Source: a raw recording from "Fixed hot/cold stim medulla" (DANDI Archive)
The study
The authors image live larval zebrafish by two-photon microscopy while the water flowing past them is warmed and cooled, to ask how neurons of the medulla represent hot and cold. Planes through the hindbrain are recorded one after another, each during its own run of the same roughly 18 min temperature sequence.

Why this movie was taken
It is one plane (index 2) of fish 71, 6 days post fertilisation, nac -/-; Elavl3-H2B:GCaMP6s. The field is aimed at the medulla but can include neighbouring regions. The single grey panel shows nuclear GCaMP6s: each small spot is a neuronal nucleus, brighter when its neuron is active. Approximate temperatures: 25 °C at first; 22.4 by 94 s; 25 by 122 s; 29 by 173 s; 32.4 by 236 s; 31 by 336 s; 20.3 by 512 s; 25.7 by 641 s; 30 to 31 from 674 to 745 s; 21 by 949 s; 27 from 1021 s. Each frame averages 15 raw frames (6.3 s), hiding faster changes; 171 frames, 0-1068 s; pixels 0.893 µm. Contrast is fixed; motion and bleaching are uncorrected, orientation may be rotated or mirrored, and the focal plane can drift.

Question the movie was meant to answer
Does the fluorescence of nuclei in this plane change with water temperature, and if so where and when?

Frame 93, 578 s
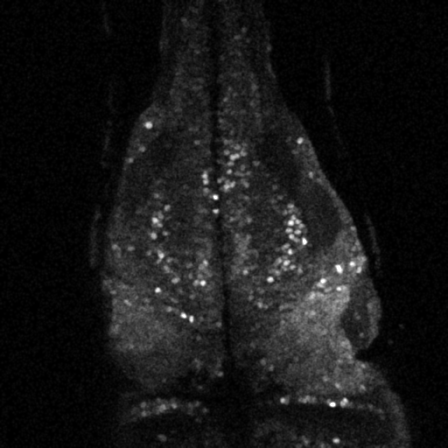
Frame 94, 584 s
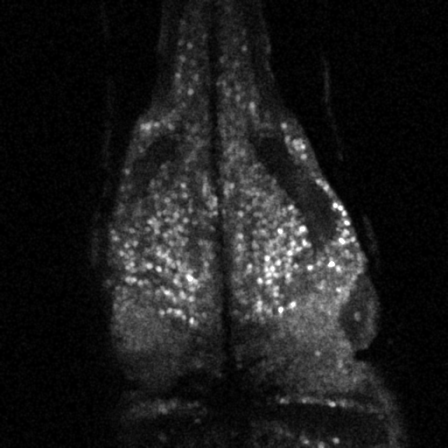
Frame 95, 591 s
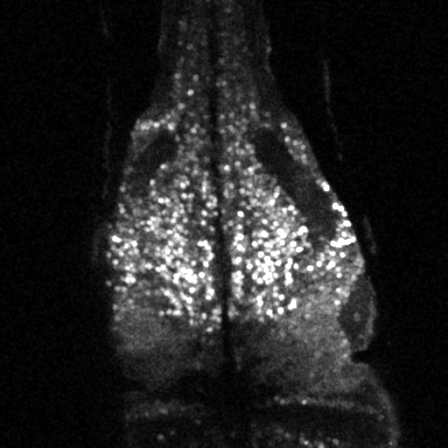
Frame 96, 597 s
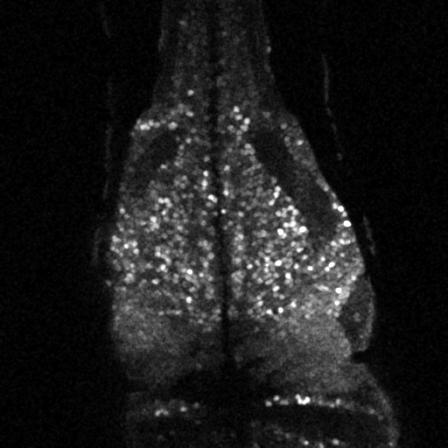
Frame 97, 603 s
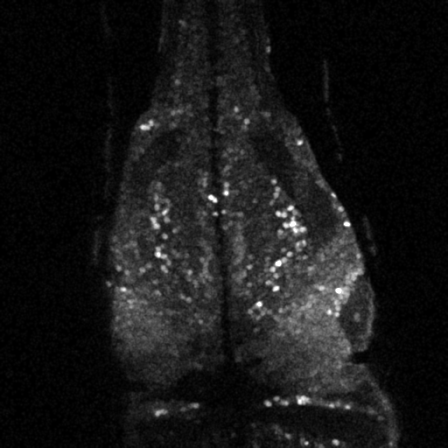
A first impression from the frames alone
The medulla-wide burst leaves the granule-like cells unrecruited, which bears on the swimming explanation of their cold response. At 584-597 s medullary nuclei brighten massively on both sides while the granule-like population keeps its diffuse glow. If the burst accompanied a struggle, as suspected, then strong motor activity did not engage these granule cells, making swimming a weaker explanation for their rises in the cold. If the burst was not motor, it is an unusual internal medullary event. Either reading is informative; struggles and swims may recruit different granule cells.

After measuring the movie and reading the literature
One big medulla burst spared cold-active cells
For about 20 seconds most nerve cells in the middle of this young zebrafish's hindbrain lit up together while a nearby group that responds to cold water stayed dark, but during one similar burst in colder water, in another recording of the same fish, that kind of group did light up.

What could not be tested comes first: there is no tail record, no raw frames and no cell-type marker, so neither 'motor' nor 'granule cell' is established.

At 584-597 s, near 25 °C, nearly the whole medulla of this larva lit up on both sides; 171 nuclei chosen for being bright rose about fourfold at frame 95. Rostrolateral to it lie two lobes of small, dense, granule-like nuclei that light up in the cold. During the burst none of 48 such nuclei away from the medullary border exceeded 3 SD, whereas 38 of 48 did in the cold. Their median still rose 6%, so a small or diffuse response is not excluded. The focal plane moves with temperature here, but at the burst it returned near its cold position, so the cells were in view. Averaging over 6.3 s could hide a brief response, though not one like the cold response. The observation stands for this one event.

The inference is weaker. Across 14 bursts in five movies of two fish, lobe responses were within ordinary fluctuation in 11. In three they were not, and in one, plane 4 of the same fish at about 21 °C, the rise (about 0.4 to 0.83, one frame after the medulla) exceeded all 17 temperature-matched frames. That single exception coincides with a cold peak, and surrounding tissue brightened too, so spill or cold activity remains possible. In fish 62, medullary activity predicts lobe activity one frame later (r about 0.35; no circular shift as large).

Is recruitment gated by cold? The four bursts below 22.5 °C gave larger responses than the ten warmer ones, but I chose that cut-off after seeing the data, three of the four do not beat temperature-matched frames, the correlation with temperature is not significant, and one warm burst was followed by a late rise. It stays a hypothesis.

The better argument against large bursts as the source of the cold signal is separate: in planes 2 and 4 of fish 71 the lobe cells stayed elevated for over two minutes while mean medullary signal was flat. This does not hold for fish 62, whose medulla is active in the cold, nor exclude small swims; caudal nuclei also rise in the cold.

No source paper was found. The nearest work opened, PMC10310322, maps thermal and behavioural coding; PMC6134141 excluded struggles. Only the burst-versus-cold-cell comparison remains as new, and key granule-cell papers could not be read. Tail tracking over many bursts at matched temperatures would decide it.

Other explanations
1. First reader's conclusion that strong motor activity does not engage these cells, so swimming is a weak explanation of the cold rise. For: main movie and 11 of 14 bursts. Against: plane 4 frame 156, the lagged coupling in fish 62, no motor record, and struggles need not resemble swims. As a general statement about 15%.
2. Focus artefact hides the response. Against: plane index matches the cold plane. 5%.
3. The plane 4 rise is cold activity or medullary spill. For: it falls on the second cold peak; the surrounding annulus also rises; single event; the same phase without a burst in the main movie reaches 0.65. Against: background subtracted, one-frame lag, larger in the half farther from the medulla (+0.75), 0 of 17 temperature-matched frames as large. 25%.
4. Temperature or state gates recruitment. For: the 4 bursts below 22.5 °C gave +0.52, +0.64, +0.21, +0.32 and the 10 warmer ones -0.23 to +0.14 (rank test p=0.001, cut-off chosen after seeing the data, planes and 2 fish pooled). Against: correlation with temperature not significant (rho -0.42, p=0.14); 3 of those 4 do not beat temperature-matched frames; fish 62 frame 129 rose late (+0.54) at 26.9 °C. 15%.
5. Non-motor event (seizure-like, arousal): not excluded, 15%.
6. Small, sparse or brief lobe responses hidden by slow nuclear indicator and 6.3 s averaging: 15%. Rivals are not mutually exclusive.

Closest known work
Nearest opened: PMC10310322 (passages), thermal and behavioural encoding across the larval brain; behaviour-driven neurons enriched in hindbrain, and a cold-excited cluster in hind- and midbrain. Same: cold and behaviour signals both lie in hindbrain. Differs: no burst-versus-cold-cell comparison in the passages read. What is left as new is only that comparison.
PMC6134141 (passages): hindbrain and cerebellum during swimming; obvious struggles were excluded. Same region; other stimulus, and this kind of event left out.
PMC11255392 (passages) and PMC5701187 (passages): granule cell responses to light and optokinetic stimuli; no temperature or struggles in the passages read. They cite Knogler 2017 (sensorimotor granule representations), the most relevant lead, not returned by search and not read.
PMC12889612 (passages): state-dependent medullary and cerebellar activity; not temperature.
Not readable: PMC5985529; Lin 2020, whose listed id opened an unrelated paper.

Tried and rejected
Focus loss at the burst (rejected). Box averages of the lobes (contaminated by border medullary nuclei; replaced by core nuclei and background subtraction). Burst maps with symmetric baselines (confounded on temperature ramps). Smaller cord and medulla events in the main movie: correlation with lobe cells 0.05 and 0.04, a weak null because they are few and small. Temperature gating of recruitment: suggestive split, fails temperature-matched test in 3 of 4 cold bursts. Rostral band dimming at frames 94-95 then rebound: confounded by the plane step, not pursued.
Could processing have produced the result? Averaging 15 frames can hide brief lobe activity but not the sustained cold-type rise; missing motion correction was handled by rigid registration only; display clipping affects the medulla peak, not the lobes.

